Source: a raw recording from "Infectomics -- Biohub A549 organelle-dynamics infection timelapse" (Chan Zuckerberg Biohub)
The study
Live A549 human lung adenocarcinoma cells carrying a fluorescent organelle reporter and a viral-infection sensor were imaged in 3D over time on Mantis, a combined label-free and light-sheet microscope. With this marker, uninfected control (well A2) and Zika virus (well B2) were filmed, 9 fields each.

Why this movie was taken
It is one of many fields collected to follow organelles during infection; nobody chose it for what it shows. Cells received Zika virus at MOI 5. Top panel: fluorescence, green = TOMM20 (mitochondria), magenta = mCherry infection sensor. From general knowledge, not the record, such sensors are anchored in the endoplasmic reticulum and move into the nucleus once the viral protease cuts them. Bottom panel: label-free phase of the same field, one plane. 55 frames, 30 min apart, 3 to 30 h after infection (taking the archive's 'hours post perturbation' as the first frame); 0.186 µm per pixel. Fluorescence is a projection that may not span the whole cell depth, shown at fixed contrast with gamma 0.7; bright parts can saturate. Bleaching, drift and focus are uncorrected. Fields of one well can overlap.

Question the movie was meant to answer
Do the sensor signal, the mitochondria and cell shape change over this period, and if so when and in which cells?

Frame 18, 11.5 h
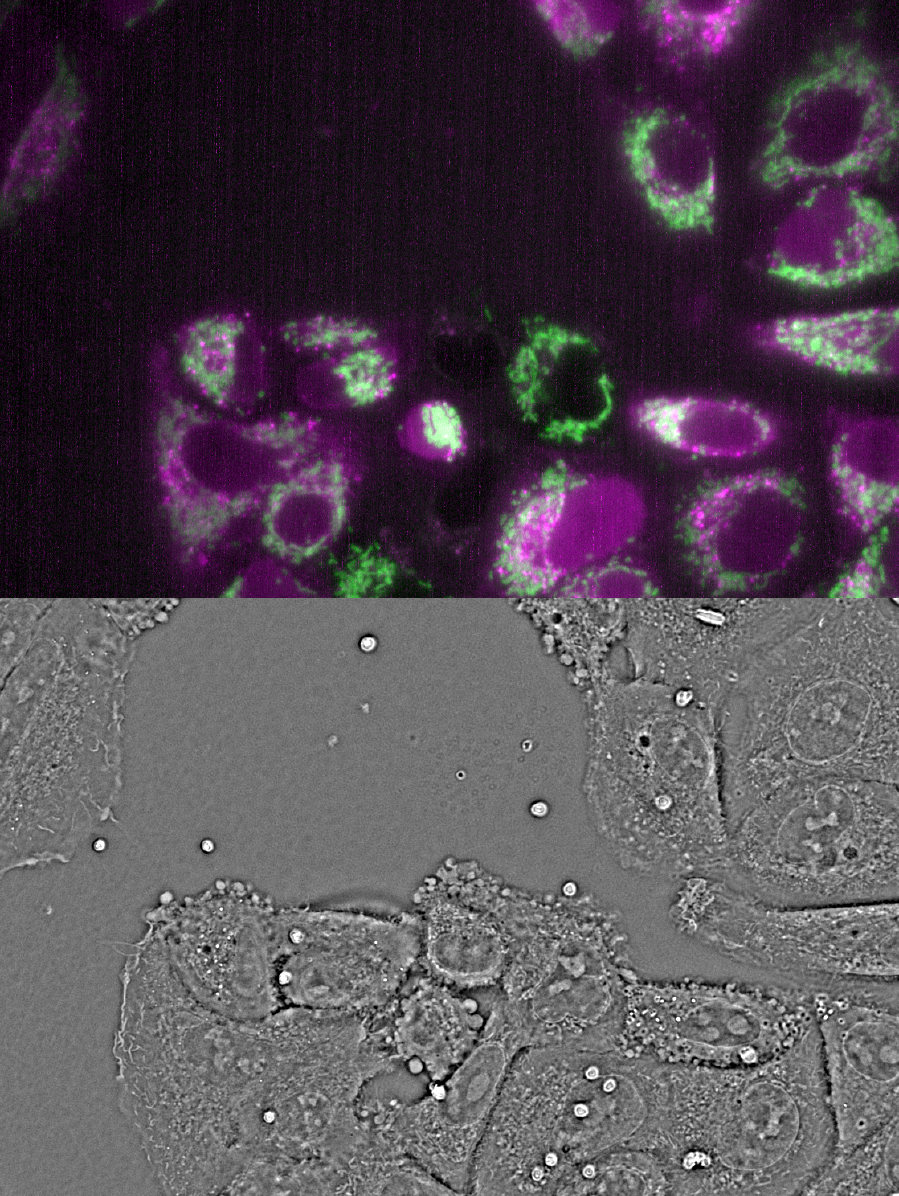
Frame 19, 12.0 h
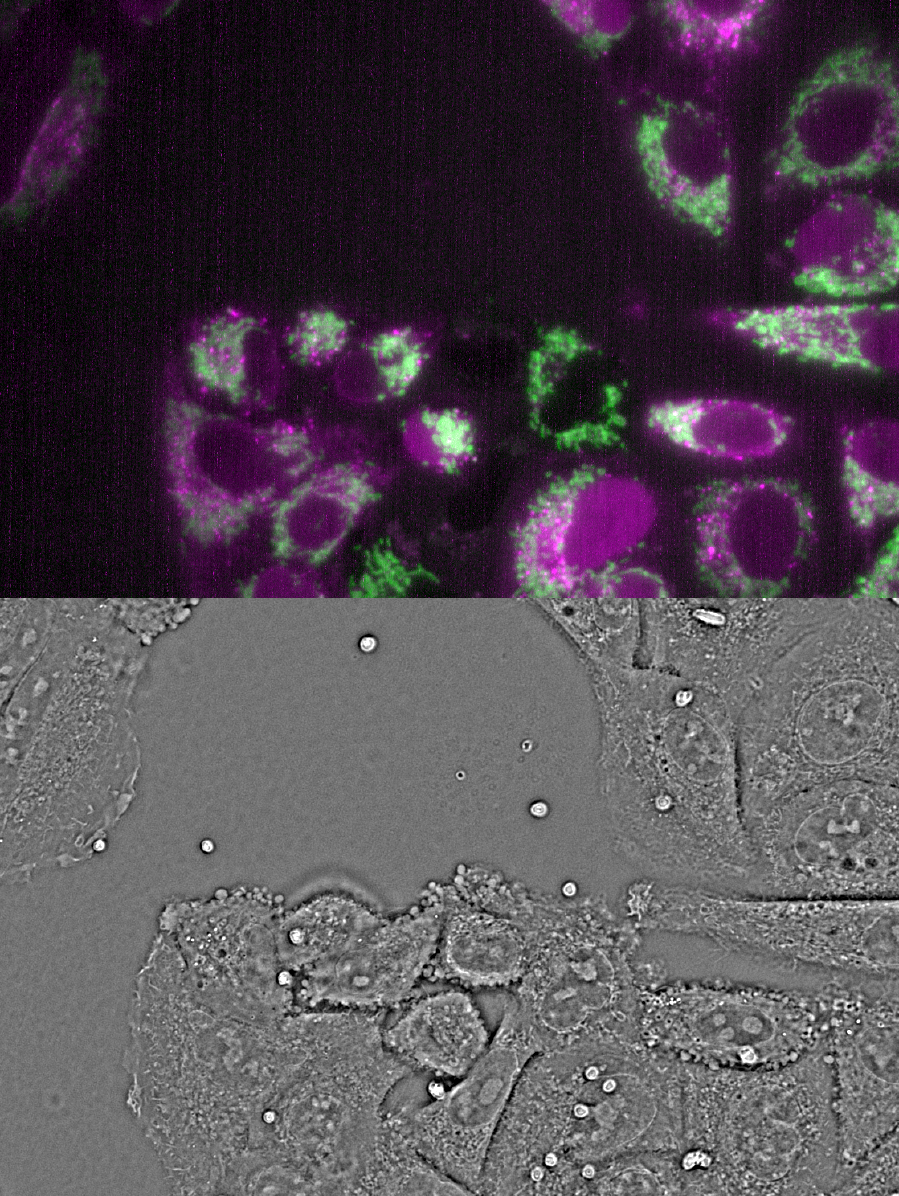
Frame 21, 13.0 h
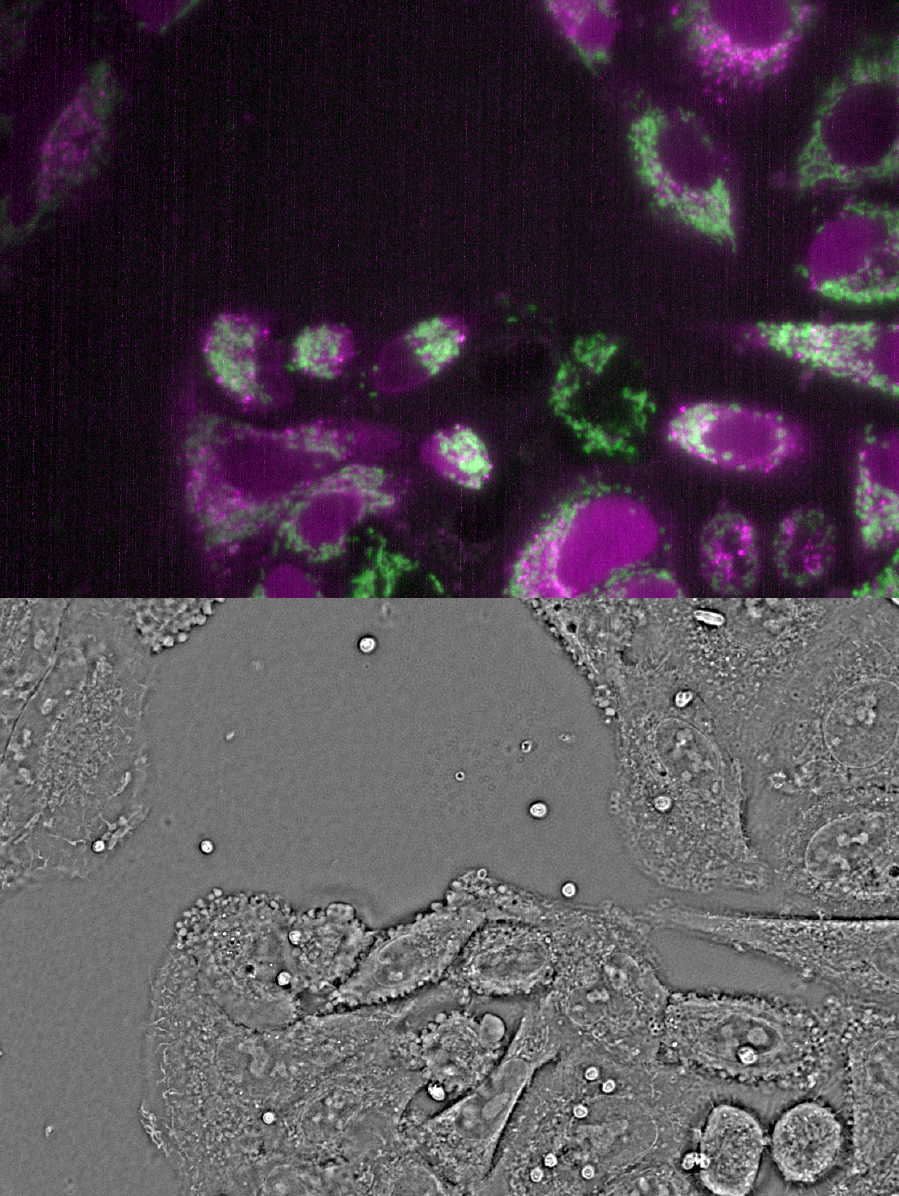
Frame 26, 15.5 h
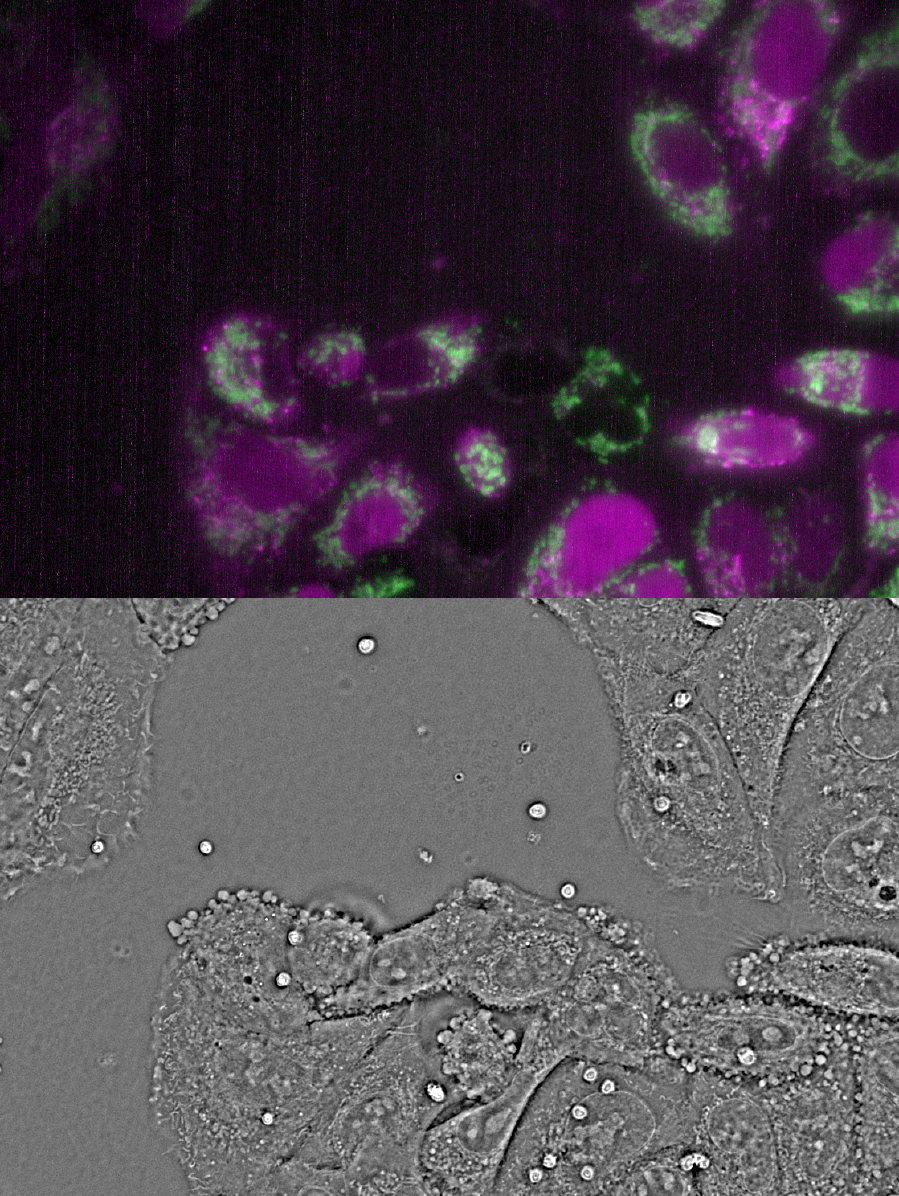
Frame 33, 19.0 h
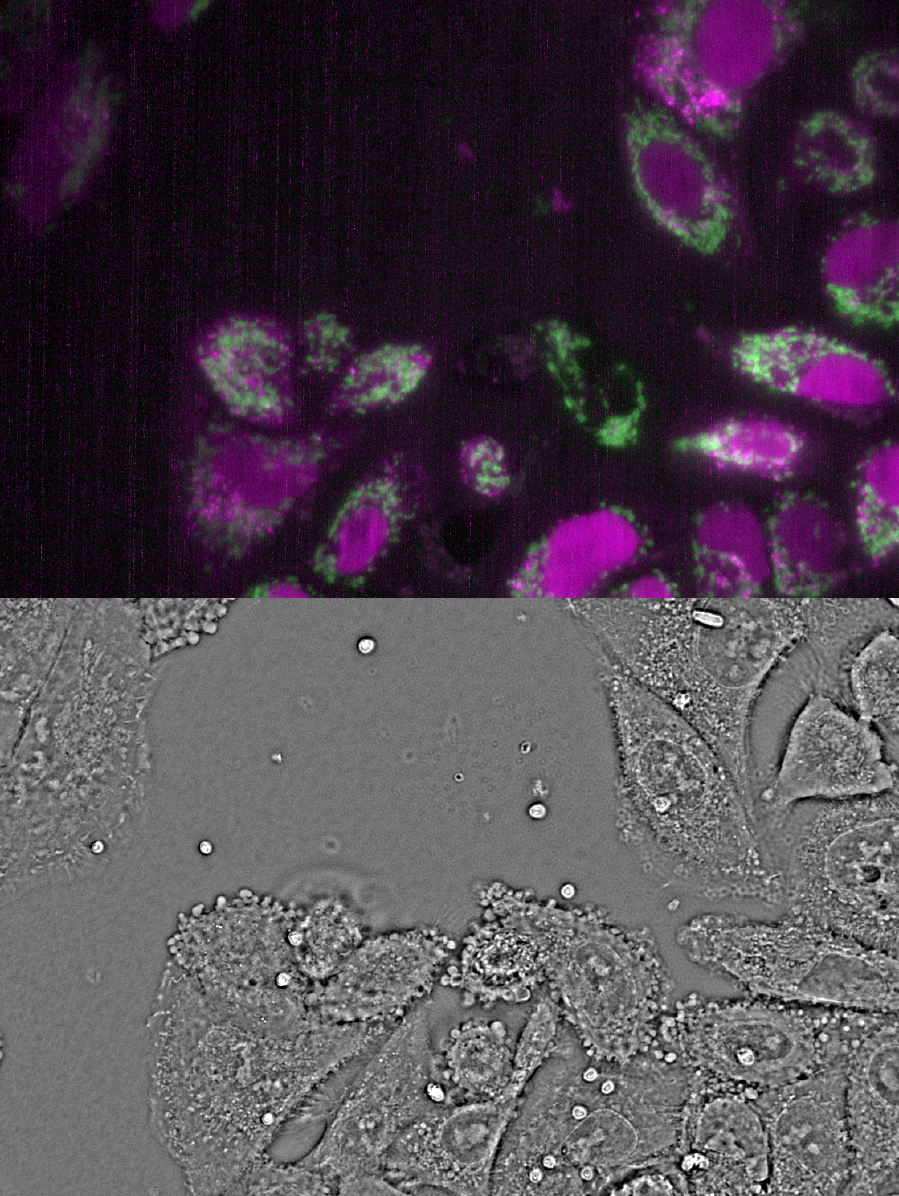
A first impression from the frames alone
A rounded, blebbing cell loses TOMM20 but keeps compact mCherry without breaking up: possible cell-in-cell or acidified fate. Seen: this cell rounds and blebs at 11.5 h and stays a round body among neighbours for many hours. Its TOMM20 thins from about 21.5 h and is nearly gone by 26.5 h, and a compact, smooth sensor ball is present by 27.5 h and persists. The cells that clearly die fragment within about an hour, so this is a different course. Known: many green fluorescent proteins dim at acid pH while mCherry resists acid and proteolysis; engulfed (entotic) cells can stay round and alive for hours before lysosomal degradation. Inference: the cell may be partly or wholly engulfed by a neighbour, possibly the reporter-free one whose outline lies against it, and green loss with red retention could mark acidification. The green fluorophore is not stated, the phase view is one plane, and slow non-apoptotic death, mitophagy or mitochondria outside the imaged depth remain alternatives.

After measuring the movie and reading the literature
Rounded infected cell: depth shift likelier than engulfment
One rounded cell in a Zika-infected culture loses its mitochondrial signal and later shows a red ball, which fits its own sensor-filled nucleus coming into the imaged depth better than being swallowed by a neighbour, though one image plane cannot settle it.

The deciding test, looking for mitochondria at other depths, could not be run: the movie is a projection, with one phase plane. What follows concerns one cell, compared with one similar cell.

Seen. A daughter of the 3.5 h division rounds and blebs at about 11 h, briefly relaxes at 13.5 h and stays rounded and unfragmented to 30 h. Its green mitochondrial signal disappears, from 1129 units at 12 h to 265 at 22.5 h and 25 at 30 h in the widest disc, while the field loses about half.

The claim that red is kept while green is lost needs correcting. Red also falls, 1091 to 275 at 26.0 h, when phase still shows an intact cell. It then climbs to 1052 within 3 h as a smooth 7 µm disc, concentric with a nucleus-like body in phase and as bright as other infected nuclei.

Inferred. The simplest account is the cell's own nucleus, filled with cleaved sensor, entering the imaged depth as mitochondria leave it. The record says the projection may not span the whole cell, so it could produce the late part of this pattern. A second rounded cell in the same movie shows a similar sequence and reverses: green 291, then 55, then 240, as a red ball appears and mitochondria return on its other side. That cell kept a thin green rim, and a 1.25-fold field-wide rise helped its recovery. My first numbers for it were off-centre and too extreme; they are replaced.

Against this reading, green returned in only 1 of the 2 cells, and not in the target. The target's decline to 24.5 h, 6.4-fold, was the steepest of 5 automatic tracks, followed by the second rounded cell at 5.1. Real mitochondrial loss or slow dying may therefore contribute; I give it 28% as the main cause.

Engulfment has no positive evidence. Bare substrate borders the cell, its blebs project into the gap until about 21 h, and no host rim or crescent nucleus was found. Late concentric rings, and overlap outside the plane, keep it from being excluded. No pH or membrane marker tests it. Published entotic acidification was measured in identified cell-in-cell vacuoles.

None of five other movies showed the same course. Round red discs lacking green were detected in none of 2 control fields and 3 of 3 infected fields; those listed were nuclei, debris or dead cells. The nearest known work already shows nuclear reporter accumulation and slow death of Zika-infected A549 cells. What is left as new is one slow, unexplained cell. No paper on this dataset was found.

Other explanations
1. Real TOMM20 loss in a slowly dying infected cell, with a condensed nucleus (about 28%; can coexist with depth change). For: steepest decline of 5 tracks, no return, small final body. Against: joint loss of both channels, then red recovery; no lysis.
2. Engulfment and acidification (about 4%). For: it touches neighbours; green is gone with red present; the late concentric rings in phase could be drawn as a body inside another. Against: bare substrate borders it and its blebs project into that gap until about 21 h; the outer ring is its own continuously followed outline; no crescent host nucleus was seen; red fell before rising. Not excluded: overlap above or below the one phase plane. No pH or membrane marker was available.
3. Bleaching or whole-field focus alone (about 2%). Against: field green is 16.5k, 16.6k, 16.5k, 17.1k, 16.4k over 25-27 h while this cell falls 170 to 33.
4. Mis-tracking or debris (about 1%). Against: the ball stays inside the followed outline; a separate red fragment lies beside it from about 27.5 h.

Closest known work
Nearest: PMC5850402 (opened). A549 cells with a Zika protease nuclear-translocation reporter, filmed live; same reporter principle, and over 50% die within 16 h of translocation. Differs: GFP reporter, DIC, no mitochondria; no long-rounded cell in the passages read. Left over: only one slow, non-fragmenting cell with TOMM20 dimming of unproven cause.
PMC7822940 (opened): vacuole pH falls sharply as engulfed cells die. Same as the proposed mechanism; differs: identified cell-in-cell structures, keima, no virus.
PMC7381349 (opened): Zika fragments mitochondria and lowers their potential in fixed RPE cells; no TOM20 loss in the passages read.
PMC10539660 (not opened, abstract): Zika NS4A triggers mitophagy in trophoblast cells; bears on rival 1.

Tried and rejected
My first measurement of the comparison cell (260 to 19 to 225) used discs that were off-centre (seen) and overstated the dip; a check replaces it. Looked for enclosing rim, vacuole and crescent nucleus: none seen. Saturation and whole-field loss do not explain it. Disc-detector counts are not a frequency of this fate. A vacuole-like clearing in the left neighbour is another cell and was not pursued.

